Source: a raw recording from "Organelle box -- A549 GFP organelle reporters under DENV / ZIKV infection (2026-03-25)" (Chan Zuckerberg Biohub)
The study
Live A549 human lung adenocarcinoma cells, each well carrying one GFP-tagged organelle marker (NPM1, H2BC21, ACTB, SLC3A2 or G3BP1), were imaged in 3D every 6 hours on a spinning-disk confocal, in two uninfected wells, a dengue-infected well and a Zika-infected well per marker.

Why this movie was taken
It is one of 9 fields from dengue well C5 with the G3BP1 marker, in a collection for comparing organelle reporters across conditions; it was not chosen for what it shows. Left panel: GFP-tagged G3BP1, a marker for stress granules, as a maximum projection that may not span the full cell depth (gamma 0.7, fixed contrast; brightest parts can saturate). Right panel: the same field in label-free phase, one plane, reconstructed from brightfield. Scale 0.353 µm per pixel. Only 4 frames, at 0, 6, 12 and 18 h after the first; filming began a few hours after virus was added, exact delay and dose not given. No channel reports which cells are infected. Cells can move, divide or detach unseen between frames; bleaching, drift and focus are uncorrected.

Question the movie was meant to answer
In a dengue-exposed well, do the distribution and brightness of G3BP1-GFP, or the number and shape of the cells, change over 18 h, and in which cells?

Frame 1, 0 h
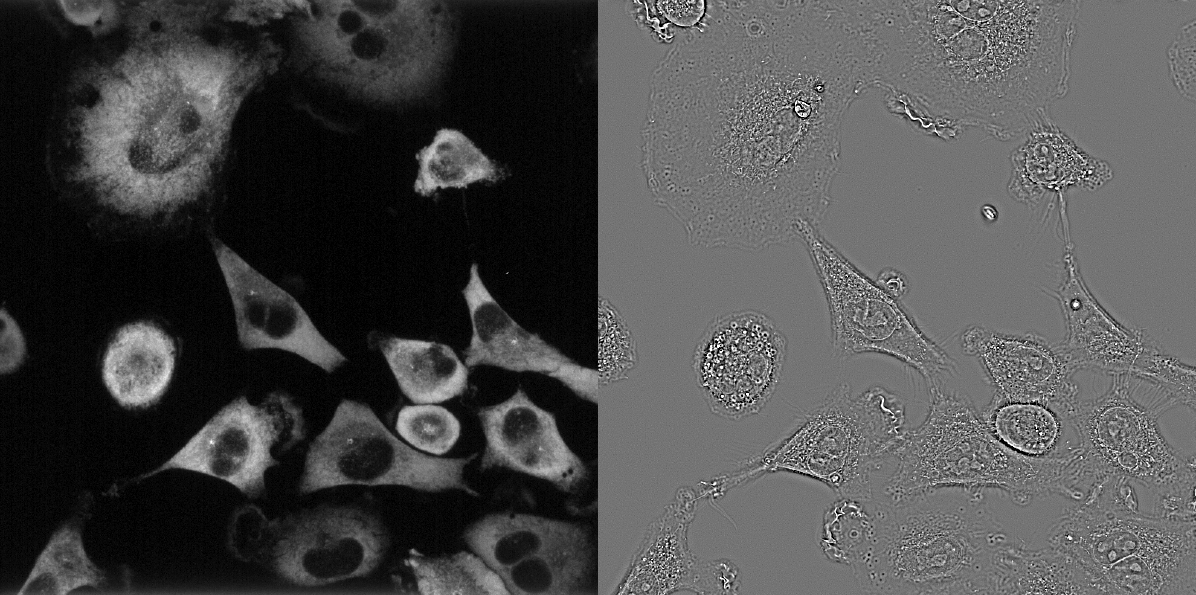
These A549 lung epithelial cells carry GFP on G3BP1, an RNA-binding protein that normally stays dispersed in the cytoplasm. When translation stalls, for example after eIF2α phosphorylation, untranslated mRNA is released and G3BP1 condenses with it into stress granules. Dengue replicates on ER membranes and makes double-stranded RNA that can trigger this response, yet several studies find that flaviviruses suppress it [PMC4996823], and dengue noncoding RNA binds G3BP1 [PMC4081823]. An even signal would therefore not rule out infection.

At this first time point, probably hours into exposure, most cells look unstressed by this marker: G3BP1 fills the cytoplasm smoothly and is largely excluded from nuclei. Several cells hold one or a few tiny foci beside the nucleus, unlike the many scattered granules of a full stress response. Cells in uninfected wells carry the same tiny foci, so they are probably ordinary, perhaps signal near the centrosome.

The population is already mixed. Spindle-shaped and polygonal cells sit beside very broad, flat ones, and some appear binucleate or have lobed nuclei. A smooth, rounded cell within the cluster keeps a paler, nucleus-sized centre around a bright spot. Mitotic cells in other fields instead show even G3BP1 around a dark chromosome plate, so this one is more likely loosely attached or freshly divided. Another, isolated and packed with vesicle-like granules, may be stressed or poorly attached. Brighter G3BP1 in rounded cells may partly reflect their thickness.

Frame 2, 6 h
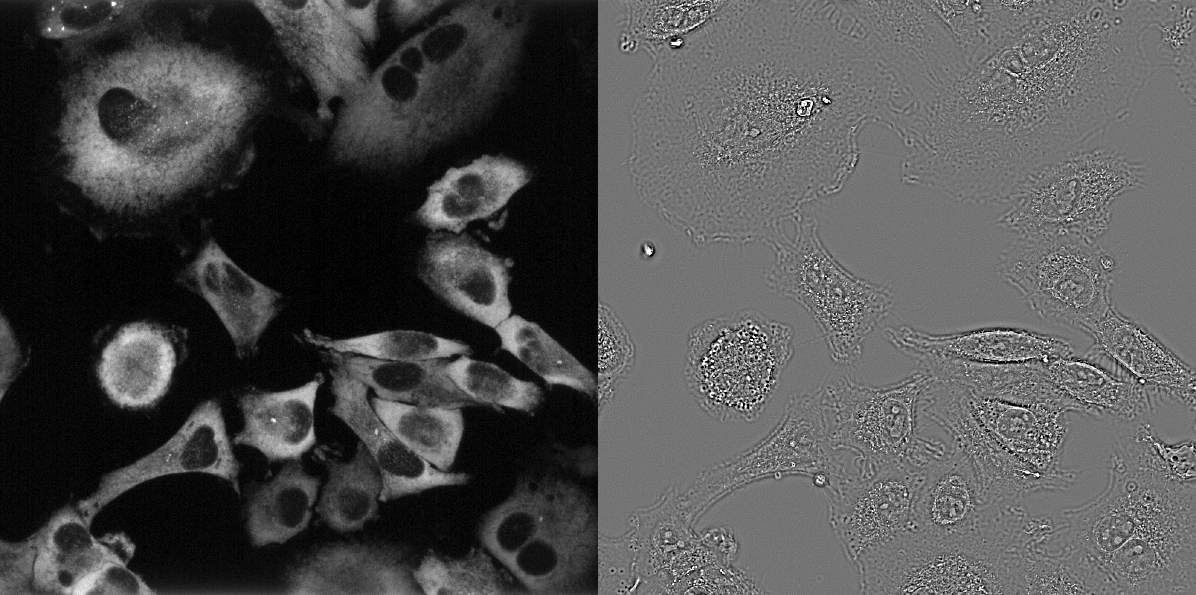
The cells rearrange and become more numerous, while G3BP1 stays mostly dispersed, so there is no field-wide stress-granule response. The central cluster now holds more, closely packed cells, several of them drawn out side by side. Division or migration could each supply them, and six-hour gaps prevent tracing daughters. A spread, angular cell with a similar paler centre now lies where the smooth rounded cell was, so that cell has probably just attached and spread rather than completed a mitosis.

The clearest exception is a cell at the upper-left edge, beside the very broad flat cell, which has several bright, separate G3BP1 foci in its cytoplasm. These could be stress granules formed after translation stalled, from viral RNA sensing or another stress; nothing shows whether this cell is infected. Two cluster cells have a single brighter focus near the nucleus, but uninfected cells carry such single foci too, so they are not evidence of a response.

The isolated granular cell remains rounded and bright but still has a thin attached margin. Six hours of rounding argues against ordinary mitosis and favours persistent stress or poor spreading, without visible death.

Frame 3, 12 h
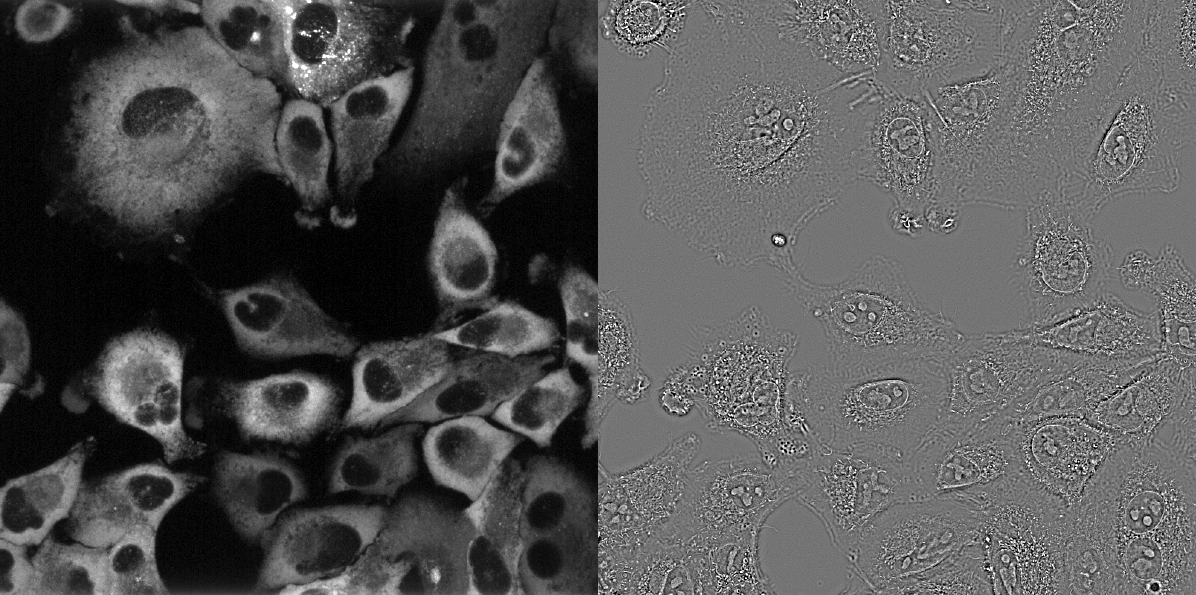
One cell now shows a much stronger G3BP1 condensation response, and two others carry a compact deposit, while most cells keep the protein dispersed. At the upper edge, just beyond the broad flat cell, the bright cell's cytoplasm holds many irregular foci, clustered around and overlying the nucleus. They fit stress granules formed after translation stalled, but G3BP1 overexpression or aggregation could also produce them. At 6 h a cell with dispersed G3BP1 reached in from this same edge, so it may be that cell responding newly; a link to the focus-bearing cell further left is less likely, and infection is not established.

The lobed-nucleus cell beside it has one large bright mass against its nucleus, and a dim cell at the lower edge has a similar perinuclear clump. Both are much larger than the tiny single foci seen earlier, and could be aggregated protein or G3BP1 gathered on perinuclear membranes. The broad flat cell remains smooth.

The isolated rounded cell has probably spread: a polygonal cell now occupies its place, with several small, dark nuclear lobes. Flattening alone could reveal lobes that thick cytoplasm had hidden in projection, so this need not mean abnormal division.

More cells now fill the field, including a side-by-side pair beside the broad cell, through division, migration or both. There is no widespread cell loss.

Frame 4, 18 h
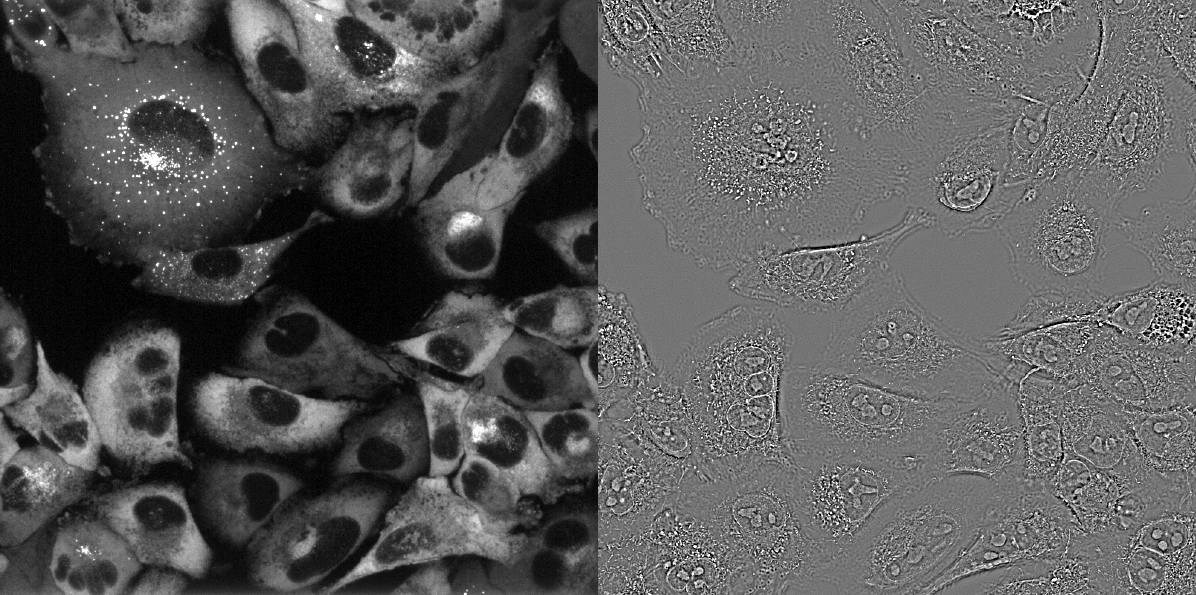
Several cells now condense G3BP1, in two patterns. The broad flat cell has changed most: its smooth cytoplasm at 12 h now holds about 140 separate, round foci, densest beside the nucleus, while its dispersed signal near the nucleus has fallen by about a fifth. Its summed signal has hardly changed, so G3BP1 has probably moved from the soluble pool into foci, although further spreading may add to the dimming. A spindle-shaped cell newly arrived beneath it carries scattered foci, as does a cell at the upper-left edge. These may be stress granules formed as translation stalled. Small, spherical foci also fit RNase L-dependent bodies, which contain G3BP1 but form without eIF2α phosphorylation [PMC7008361].

Other cells instead gather G3BP1 in a cap or cluster beside the nucleus. Many cells had a paler zone there at 12 h, including one where a bright cap now sits, so thicker cytoplasm does not explain it. Flaviviruses concentrate replication membranes in the perinuclear ER [PMC10754076], and the protein may be collecting there, though nothing marks virus. The cell with irregular foci at the upper edge still holds some. Most cells keep G3BP1 dispersed.

Two uninfected fields show neither pattern at this age, whereas two other dengue fields do, which favours accumulating viral RNA as the cause. It does not show which cells are infected. The multilobed cell has stayed well spread. Cells continue filling gaps, without widespread loss.

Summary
G3BP1 normally stays dispersed in the cytoplasm. When translation stalls, released mRNA lets it condense into stress granules, drawing down the soluble pool. Dengue RNA can trigger this through double-stranded RNA sensing, but flaviviruses are often reported to suppress it, so even G3BP1 does not mean a cell is uninfected. In A549 cells infected with dengue 4, eIF2α phosphorylation came late, after 12 h and peaking at 24 h [PMC10653888].

At 0 h nearly all cells kept G3BP1 diffuse, with at most a few tiny foci like those in uninfected cells. By 6 h one cell at the upper-left edge held several separate foci. By 12 h a bright cell further along the upper edge held many irregular foci, and two others had a compact mass beside the nucleus. By 18 h the response had reached several cells: the broad flat cell went from smooth to densely granular as its dispersed signal dimmed, a spindle-shaped cell beneath it carried scattered foci, and others had clustered or cap-like signal beside the nucleus. Meanwhile cells filled the gaps through division, migration or both, and none visibly died. A long-rounded cell spread, revealing a multilobed nucleus.

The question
The movie answers this largely for distribution, not for infection. G3BP1 distribution changes in a minority of cells: one at 6 h, about three at 12 h and more at 18 h. The 12 and 18 h frames show it best, in the broad flat cell, which can be followed throughout and gains about 140 foci while its summed signal hardly changes. Most cells keep diffuse G3BP1, with no clear uniform change in brightness. Cell number roughly doubles from 0 to 18 h, but uninfected fields fill in similarly, so this is ordinary growth and movement; individual shapes vary without a common trend.

Compared fields link the foci to virus exposure. Bright foci rise from 1 to 106 here by the same count, and from 1 to 43 and 4 to 97 in two other dengue fields; a Zika field rises from 4 to 290. Two uninfected fields stay at 14 or fewer throughout and show no granular or capped cells. With one infected well per virus and fields that may overlap, this supports a viral cause without proving it. Which cells are infected needs a viral stain.

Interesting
First, G3BP1 gathers in two patterns at 18 h: scattered round foci, and compact caps beside the nucleus. Many cells had a paler zone in that position at 12 h, and an isolated cell toward the right now has a bright cap where it was pale, so thick cytoplasm is unlikely. Caps could mark protein near viral replication membranes, which flaviviruses concentrate in the perinuclear ER [PMC10754076], or aggregates. Confidence is good that the patterns differ, low on cause. Staining for dsRNA, NS3 and ER would test this.

Second, the round foci may not be stress granules. A549 cells given double-stranded RNA make small, spherical RNase L-dependent bodies that contain G3BP1 [PMC7008361], and dengue activates RNase L in some A549 cells [PMC8177694]. Their size and roundness fit either, so confidence is low. TIA1 staining, RNase L knockout, and cycloheximide, which should dissolve stress granules but not these bodies [PMC11234502], would decide.

Third, abnormal nuclei persist: a binucleate cell near the lower right in all frames, and the multilobed cell after rounding for at least 6 h. Uninfected fields contain many binucleate and multilobed cells, so with good confidence this is ordinary in this A549 line rather than an effect of dengue. Failed division is a plausible origin; a histone marker and rapid imaging would show it.

